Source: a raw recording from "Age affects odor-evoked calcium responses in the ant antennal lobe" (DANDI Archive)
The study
The authors use volumetric two-photon calcium imaging in living clonal raider ants (Ooceraea biroi) to ask whether odour coding in the antennal lobe differs between young, nurse-like ants (about two weeks old) and older, forager-like ants (about two months old). Five general odorants, two alarm pheromones or paraffin oil solvent were given; odours were at 3% or 48%.

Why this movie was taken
It is one of many recordings across ants, ages and odours, not chosen for what it shows. A 61-day-old worker receives 3% ethanol, a general odorant, triggered from 2.4 to 7.4 s. GCaMP6s reports calcium in Orco-positive olfactory sensory axons in the glomeruli. Right antennal lobe; up is lateral, right is anterior, though the picture may be rotated or mirrored. Top row: mean of 4 planes 25-70 µm deep; bottom row: 85-130 µm; glomeruli outside these planes are missed. Left: fluorescence, contrast set per row. Right: smoothed dF/F against the first 3 volumes (dark grey no change, brighter a rise, black a fall). 40 volumes, 1.21 s apart, 0-47.18 s; 0.385 µm per pixel. Planes are aligned in x and y only: depth shifts can cause flicker or mottling, and bleaching slow dimming.

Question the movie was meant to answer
Does calcium in the glomeruli change around the ethanol stimulus in this older ant, and if so where, when and for how long?

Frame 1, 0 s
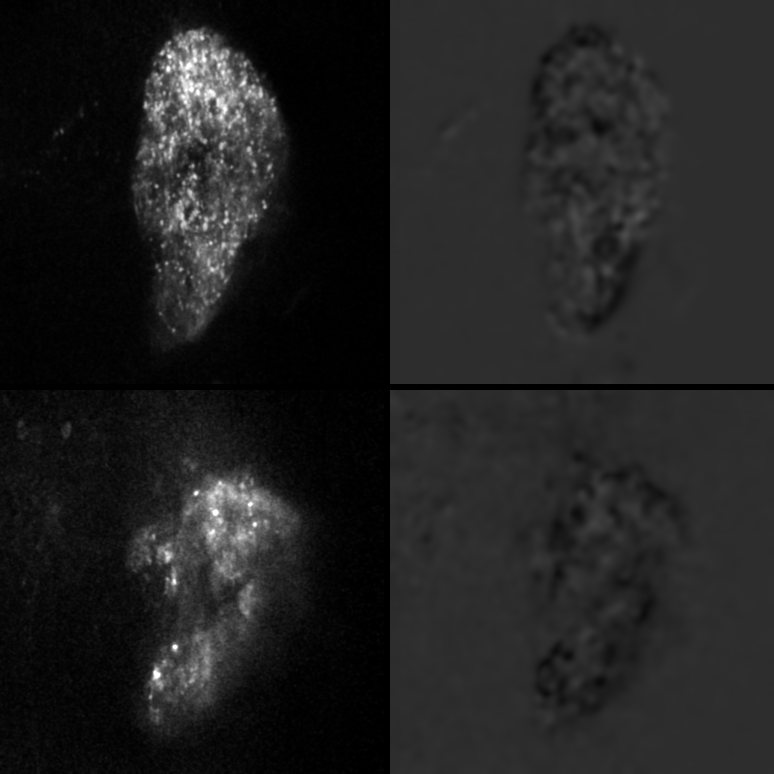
The Orco-positive sensory neurons of this 61-day-old worker send their axons from the antenna into the antennal lobe, where they end in glomeruli, compact knots of neuropil in which they synapse onto projection neurons and local interneurons. In insects generally, neurons expressing the same odorant receptor converge on the same glomerulus, so an odour is encoded by which glomeruli are activated; clonal raider ants have about 500. Odour binding opens receptor–Orco cation channels, the axons fire, and calcium enters their terminals to drive transmitter release. GCaMP6s reports that presynaptic input, not the output of the lobe. Ethanol at 3%, due at 2.4 s, asks which terminals this small, general odorant recruits.

The lobe is now at rest, before odour. Resting GCaMP6s fluorescence fills the superficial neuropil densely, with many bright puncta that are probably axonal swellings or clumped indicator, while the deeper planes show separate clusters of innervated neuropil. No glomerulus-sized patch stands out in dF/F. The fine mottling and darker margins probably reflect noise and slight tissue movement. Because this volume belongs to its own baseline, near-zero change is expected and says little about spontaneous activity.

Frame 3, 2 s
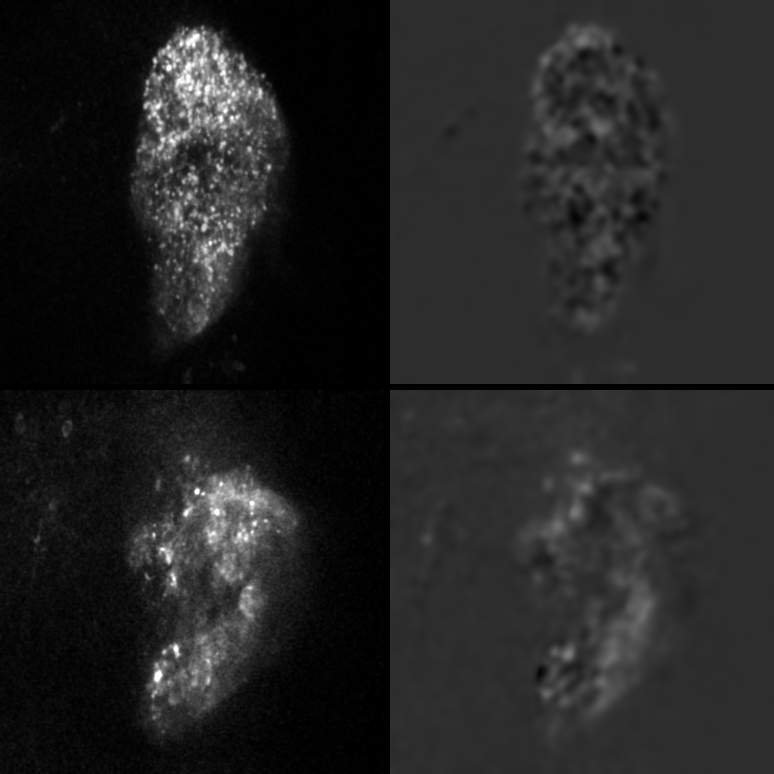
The lobe has probably shifted slightly in depth, and the sensory axons show no clear odour response yet. In the deeper planes, GCaMP6s signal rises along one long margin and at the opposite, upper border of the neuropil. These same places fell a volume earlier, as expected when one differing volume is averaged into a three-volume baseline. At the same time the superficial puncta are rearranged, the deep glomerular clusters change outline, and faint ring-like profiles appear outside the neuropil. Calcium entering terminals would brighten existing glomeruli without redrawing their anatomy, so tissue entering the imaged planes fits better. Gut, muscle or haemolymph pumping may be moving the living brain, though the frames cannot show which.

This volume falls right at the trigger. Ethanol must still reach the antenna, and GCaMP6s takes a fraction of a second to brighten, so a response this early is unlikely. If the lobe stays displaced, the bright deep margin could persist and mimic sustained activity.

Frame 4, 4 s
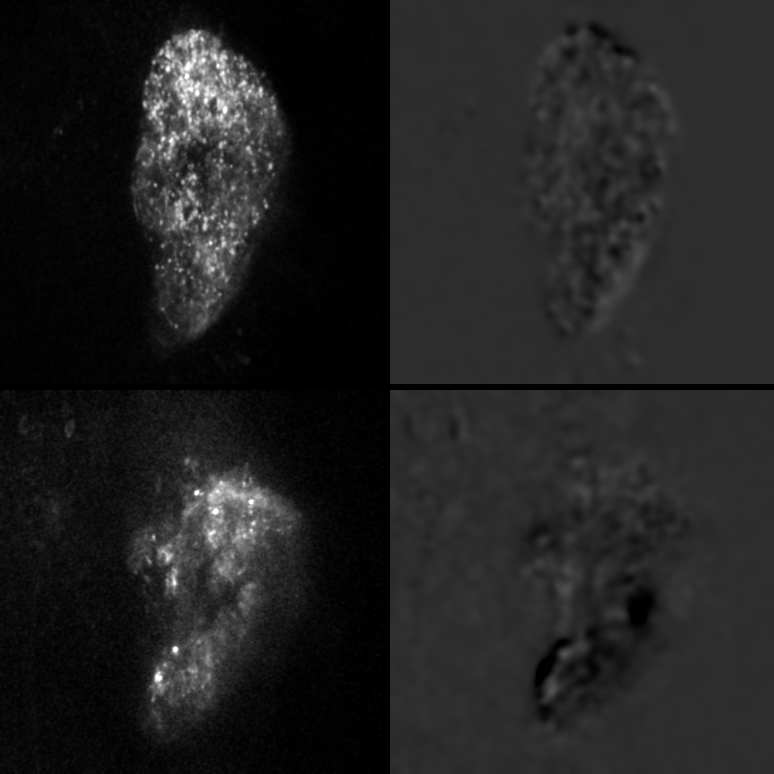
About 1.2 s after the ethanol trigger, the Orco-positive terminals show no convincing calcium rise, and the lobe has mostly swung back from its brief shift. The superficial puncta again match their arrangement before the trigger, and the brightening along the long deep margin has gone, which supports tissue movement over sustained activity. The return is imperfect: one glomerulus-sized patch on that margin has fallen about a quarter below its pre-trigger level, where a compact, well-outlined cluster has dimmed and blurred. The opposite border of the same deep lobule shows a dark crescent beside a thin bright strip, as expected when an edge is displaced. The superficial neuropil likewise loses signal at its lateral tip and gains a little along one flank.

Odours can suppress insect sensory neurons, and GABAergic local interneurons can reduce calcium entry into their terminals, so true inhibition of that glomerulus is possible. However, the simultaneous edge changes make it more likely that the glomerulus slipped out of the imaged planes. Ethanol may not yet have reached the antenna, or 3% may drive these terminals only weakly.

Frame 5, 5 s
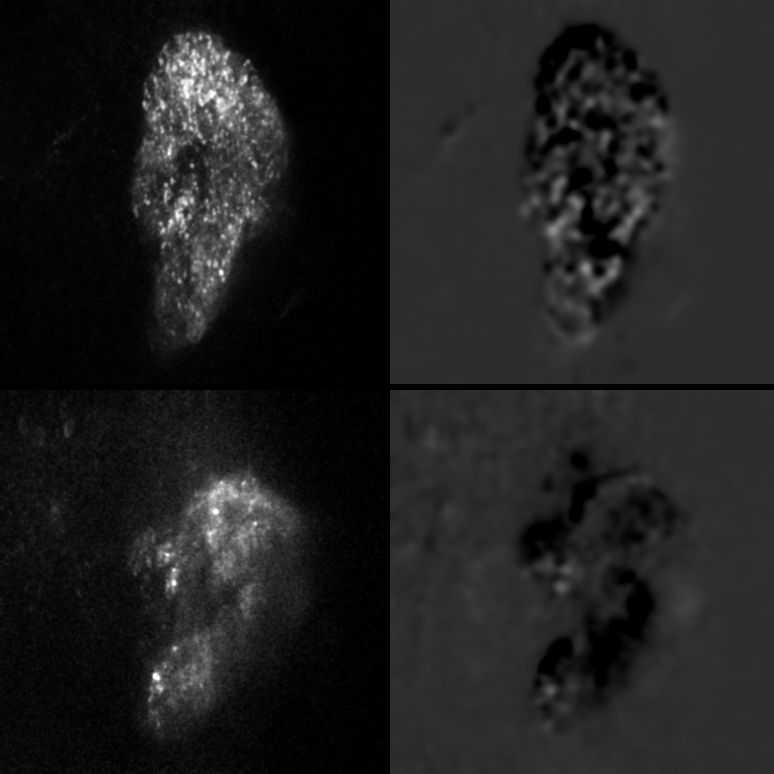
The antennal lobe has now moved much further, at both depths, about 2.4 s into the ethanol trigger, and any calcium response in the sensory terminals is hidden beneath that movement. In the superficial neuropil, the axonal puncta look smeared and regrouped, and dF/F breaks into intermixed rises and falls much finer than a glomerulus, with loss capping the lateral tip and slight gain at the medial tip. Faint fibre-like profiles have also come into view outside the neuropil. Odour-driven calcium should brighten whole glomeruli in place.

In the deeper planes, the patch lost earlier has grown into a long band of loss along the same margin, and clusters on the opposite border have dimmed too. This further weakens inhibition of one glomerulus as an explanation, though suppression beneath the movement cannot be excluded. Muscle or gut contraction is probably shifting the brain. Ethanol might have provoked a body movement, but displacement began around the trigger, so the timing does not establish that.

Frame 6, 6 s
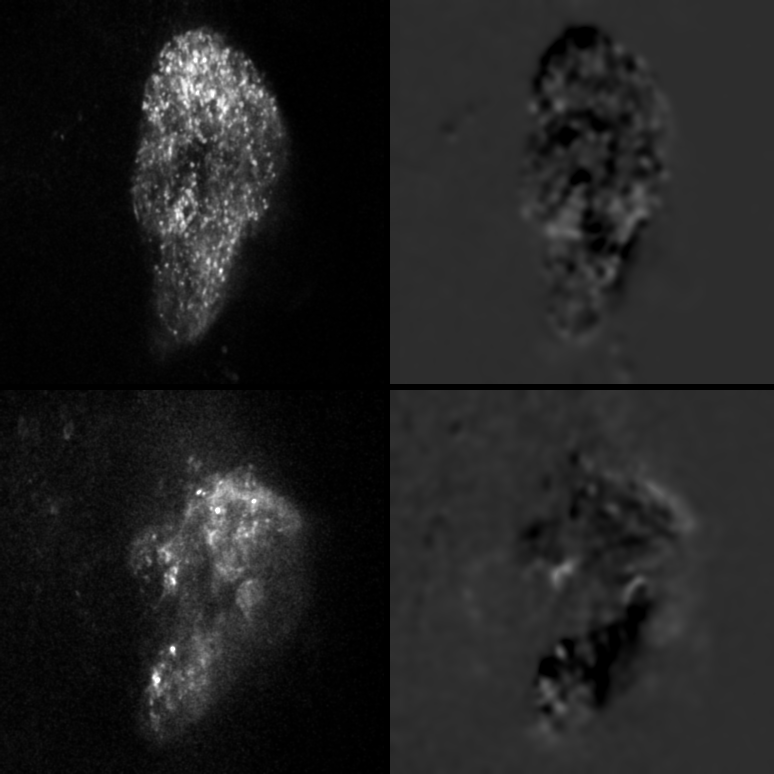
The antennal lobe is partly settling back, and 3.6 s after the ethanol trigger its sensory terminals still show no convincing calcium rise. In the superficial neuropil the axonal puncta are crisp again, dF/F rises and falls are weaker, and the fibre-like profiles outside have mostly faded. A rebound this quick fits a passing body or gut contraction better than lasting drift.

In the deeper planes, the upper clusters have regained much of their signal and a compact, probably single, glomerulus has reappeared on the long margin. Its thin bright arc beside a dark edge suggests that it returned slightly displaced rather than being released from inhibition. Loss persists along the rest of that margin and extends through the medial lobule, so the return is incomplete. One small rise has lasted two volumes in the cluster on the opposite side; it could be a weak ethanol response, but it borders a loss, so shifted puncta are at least as likely.

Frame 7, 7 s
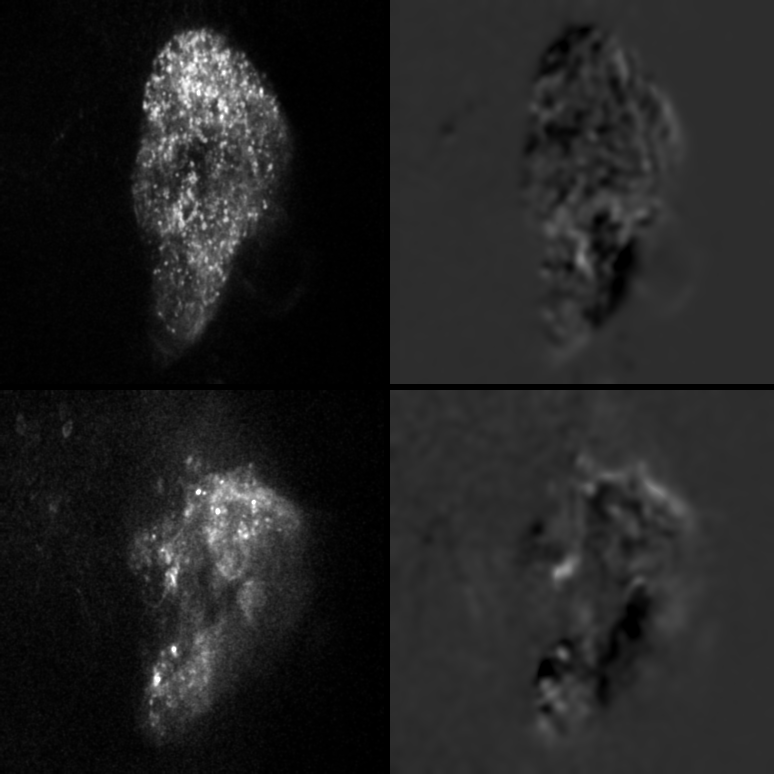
The antennal lobe is still not back in its starting position. About 4.8 s after the trigger, with the ethanol command nearly over, its sensory axons show no clear glomerular response. The deep neuropil continues to recover: loss has eased in the medial lobule and narrowed along the long margin, and the returned glomerulus stays in place. The superficial neuropil instead loses signal in a new band along the same flank, while thin rims of gain follow its outer edge and the upper border of the deep lobule. A faint arc also appears outside the superficial neuropil. Rims that trace the tissue outline across many glomeruli fit a changed tilt or depth better than calcium entry, so the earlier idea of a quick rebound was too simple.

The small rise in the opposite deep cluster has now lasted three volumes and strengthened slightly. It remains the best candidate for ethanol-driven calcium, but it coincides with bright puncta beside a loss, so displacement could still explain it. Whether it fades after odour offset while the tissue stays displaced will help distinguish the two.

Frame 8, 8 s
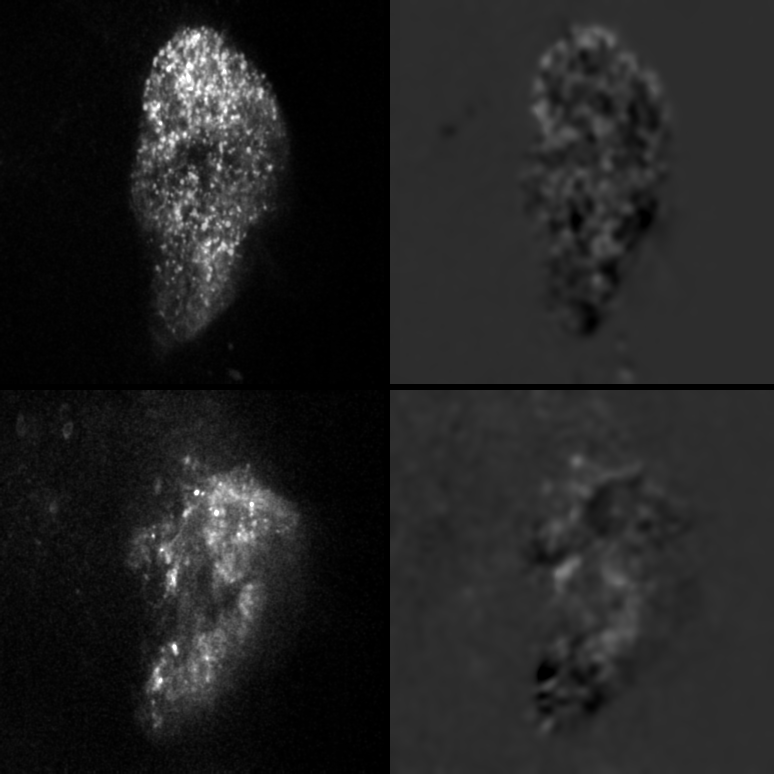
The antennal lobe has swung again about 1.1 s after the ethanol command ended, not to its starting position but to the one it briefly took at the trigger. The superficial puncta match their 2 s arrangement much more closely than that of the first volume. In the deep neuropil, clusters along the long margin have refilled, now joining the returned glomerulus to the medial lobule. The deep loss there has become a faint, broad gain, while the bright rim on the upper border has mostly faded. The band of loss along the superficial flank has also broken into fine mottling. Such simultaneous reversals at both depths show that these losses came mainly from displacement, not inhibition of the sensory terminals.

The faint gain could be a late calcium rise, but the same margin brightened in the same way at the trigger, before ethanol could plausibly act, so a return to that depth is more likely. The small rise in the opposite deep cluster persists, slightly weaker. Surviving this large movement modestly favours real calcium, but its neighbouring loss also remains. GCaMP6s decays slowly, so persistence this soon after offset does not yet decide between them.

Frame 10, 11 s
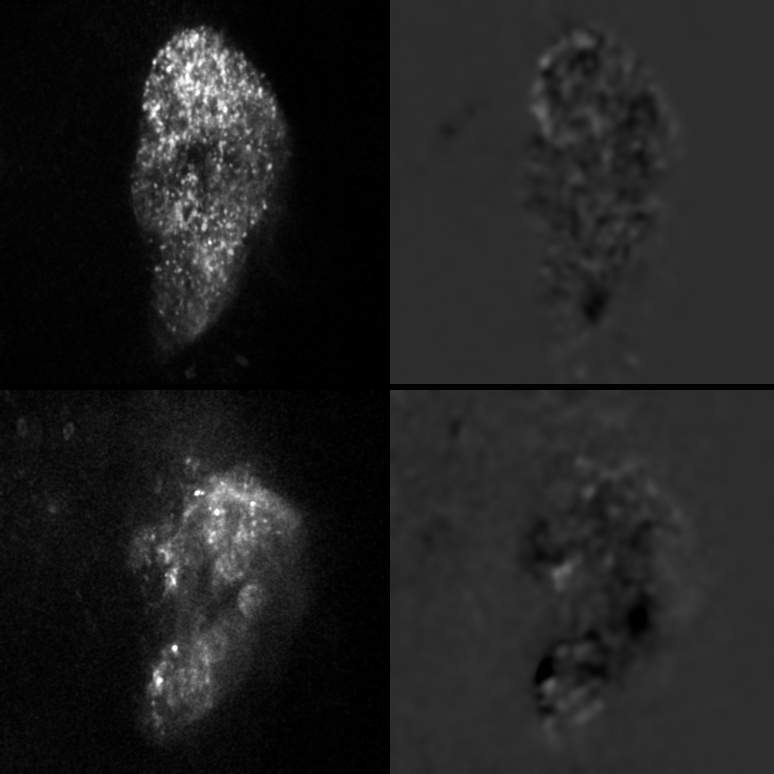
The antennal lobe is being displaced again, mainly in the deep neuropil, and still shows no clear ethanol response about 3.5 s after the command ended. The faint gain on the long margin shrinks to a thin ring around the returned glomerulus, then becomes a focal loss at that glomerulus's medial edge. The glomerulus itself remains visible as a rounder, more isolated knot as neighbouring neuropil dims. Meanwhile, the tip of the medial lobule switches from loss to patchy gain. These opposing changes in adjacent tissue fit a depth shift or tilt better than late inhibition. This margin also lost signal during the stimulus, so recurrent body or gut contractions are plausible.

The superficial terminals mostly return towards baseline, although a small loss remains near the medial tip. The candidate rise in the opposite deep cluster stays strong for one volume after the last note, then weakens. That could be calcium clearing after odour, but the fading coincides with renewed movement, so it remains unresolved.

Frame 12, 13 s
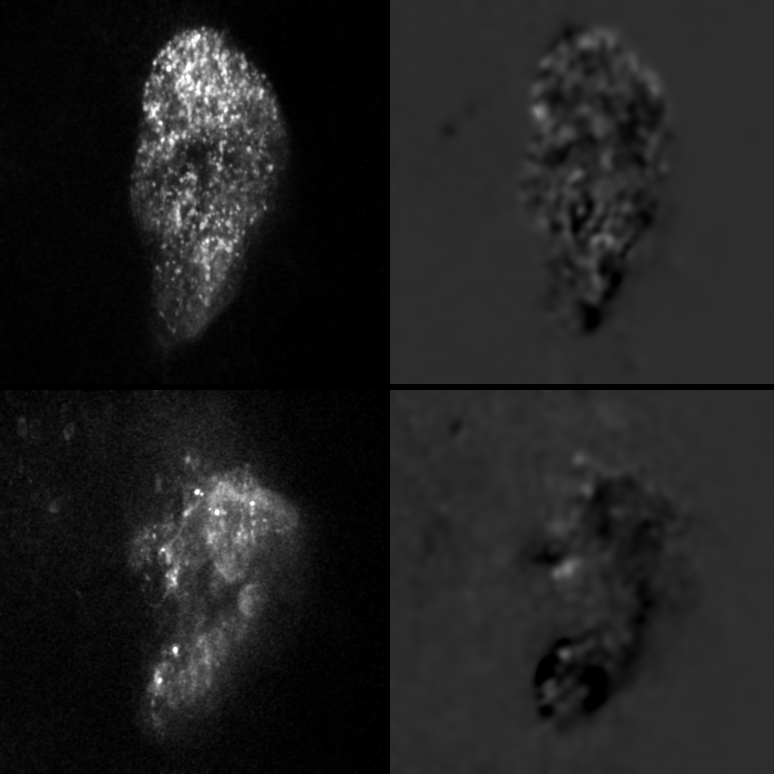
The antennal lobe keeps shifting rather than settling, and about 5.9 s after the ethanol command ended its sensory terminals show no clear odour response. The superficial neuropil first returns close to baseline, even at the medial tip, and the faint ring-like profiles outside it disappear. One volume later its puncta break into fine rises and falls, with a stronger loss at that tip. In the deep neuropil, a thin rim of gain appears along the upper border and then vanishes, while loss comes to flank both sides of the medial lobule around a mixed core. Swings this quick and opposed, tracing tissue edges at both depths, fit repeated body or gut contractions better than synchronized inhibition.

The candidate rise in the opposite deep cluster does not keep fading: it edges up from about 40 to 50% and remains compact beside its loss. GCaMP6s itself releases calcium within seconds, so this needs either continued firing or displaced puncta. Firing that outlasts an odour is possible: in Drosophila, some glomeruli show prolonged calcium in their sensory axons after the stimulus (PMC5960692). Persistence alone therefore does not decide, but the adjoining loss keeps displaced puncta the likelier explanation.

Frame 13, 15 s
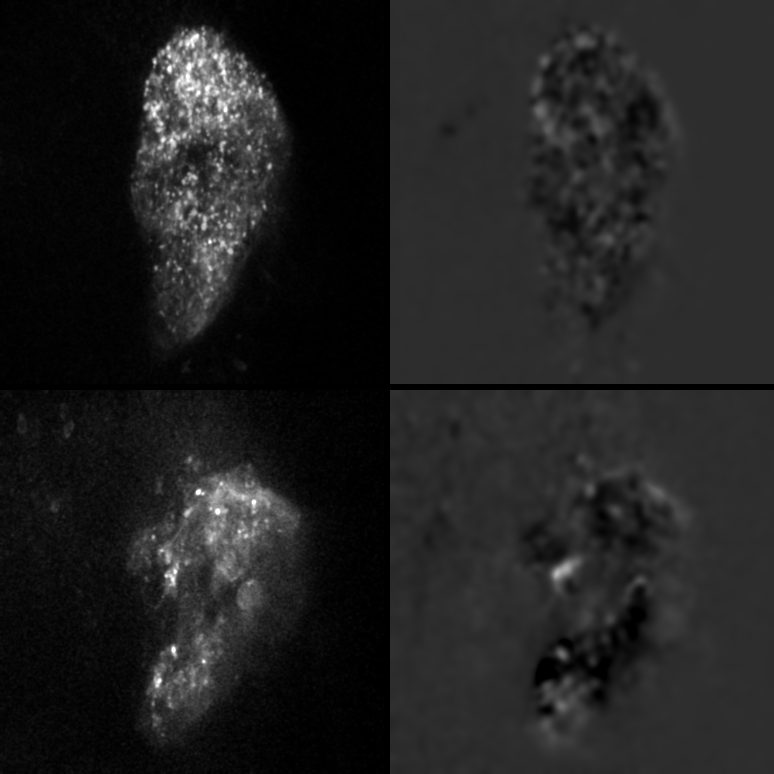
The antennal lobe has moved again, with the deep neuropil more strongly displaced, and about 7.1 s after the ethanol command ended its sensory terminals show no identifiable odour response. Loss now runs continuously from the medial lobule up the long margin to the returned glomerulus, which stands out as a round, isolated knot as its neighbours dim. The medial lobule's tip gains signal, and the thin rim of gain returns along the upper border. This resembles the arrangement late in the stimulus, so the lobe is probably revisiting similar depths or tilts with repeated body or gut contractions. Superficially, the loss at the medial tip eases while faint ring-like profiles appear beyond it, again suggesting movement.

The candidate rise in the opposite deep cluster brightens, from about 50 to 80%, and elongates as the displacement grows. That step coincides with movement, which weakens my 8 s suggestion that its persistence favoured a real response. Its lateness alone does not rule out prolonged, delayed or spontaneous firing.

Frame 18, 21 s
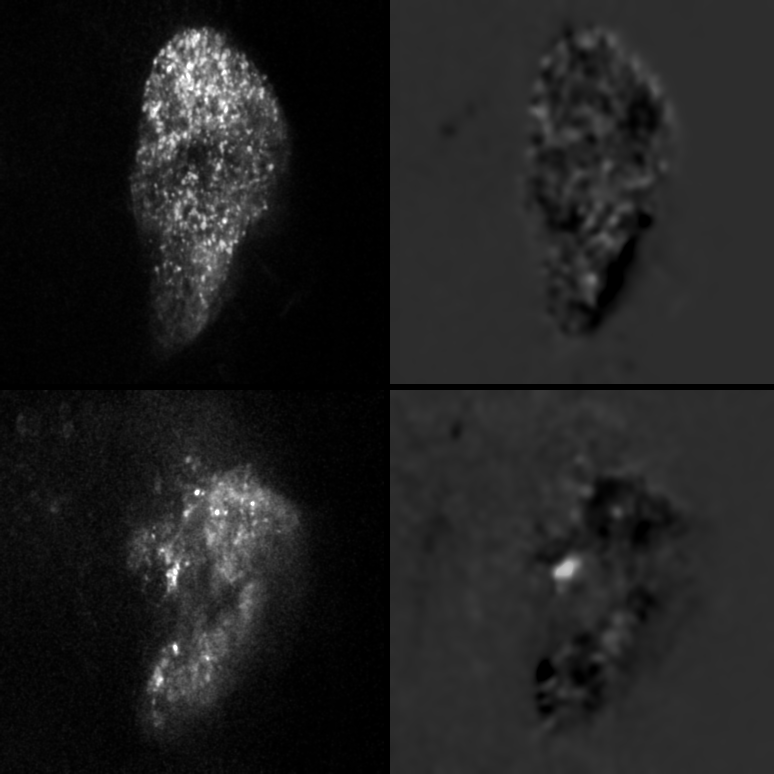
The antennal lobe keeps moving, while one small site among the sensory terminals brightens on a different schedule, now about 13 s after the ethanol command ended. In the deep neuropil, the round glomerulus on the long margin fades into a compact loss for about four volumes, then that margin refills within one volume as a continuous strip, even slightly above baseline. Loss along the superficial medial flank appears, eases and returns stronger. Such abrupt reversals again fit tissue passing in and out of the imaged planes rather than inhibition.

The candidate rise in the opposite deep cluster instead grows over about three volumes to roughly 140%, then holds as its bright puncta stay in place, almost ignoring the margin's loss and recovery. That keeps sustained or spontaneous calcium plausible, although the adjoining puncta stay about a tenth dimmer and slow depth drift could still bring bright puncta into the planes. Its lateness does not exclude ethanol: in another older ant of this study given 48% ethylpyrazine, a glomerulus went on brightening for about 10 s after the odour command. That response, however, filled a rounded area about 18 µm across, whereas this rise is a clump of puncta only about 10 by 6 µm.

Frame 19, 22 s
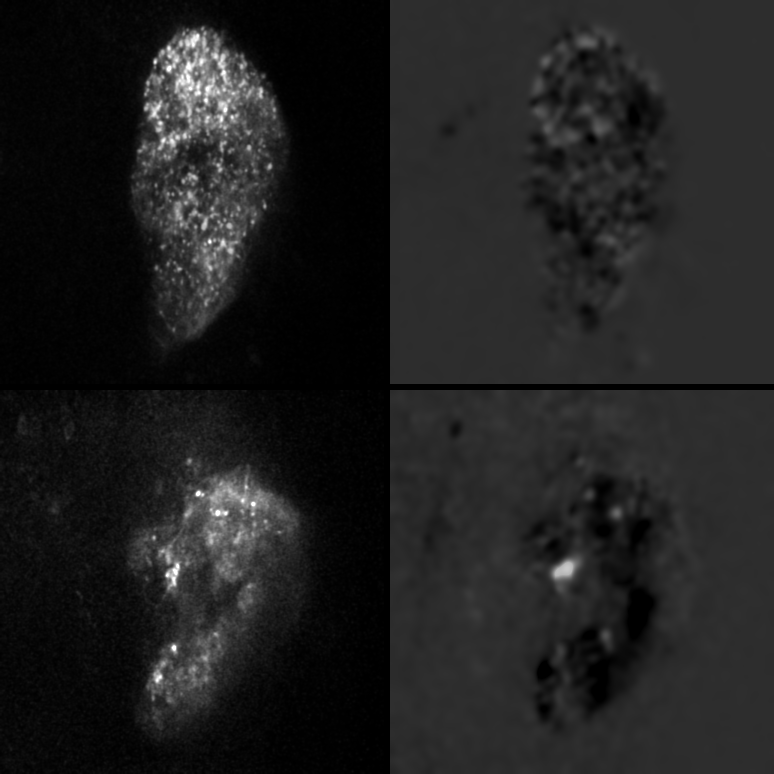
The antennal lobe jumps again, and its two depths change in opposite directions, about 14.4 s after the ethanol command ended. The superficial medial flank regains its signal within one volume as the tip's puncta refill. In the deep neuropil, the long margin that had just refilled is lost again, leaving the round glomerulus isolated, and loss spreads through the medial lobule. A tilt or depth shift explains this better than inhibition. Because planes are scanned one after another, a brief contraction could also affect one depth more than the other.

The candidate rise in the opposite deep cluster keeps nearly the same brightness and shape through this jump, which supports its independence from the margin's movement. Patchy loss persists beside it while it stays strong, so gain and loss can coexist within one cluster. A plateau could reflect sustained or spontaneous calcium, a long-lasting odour response, or puncta held in the planes by slow local drift, and its timing alone does not separate these.

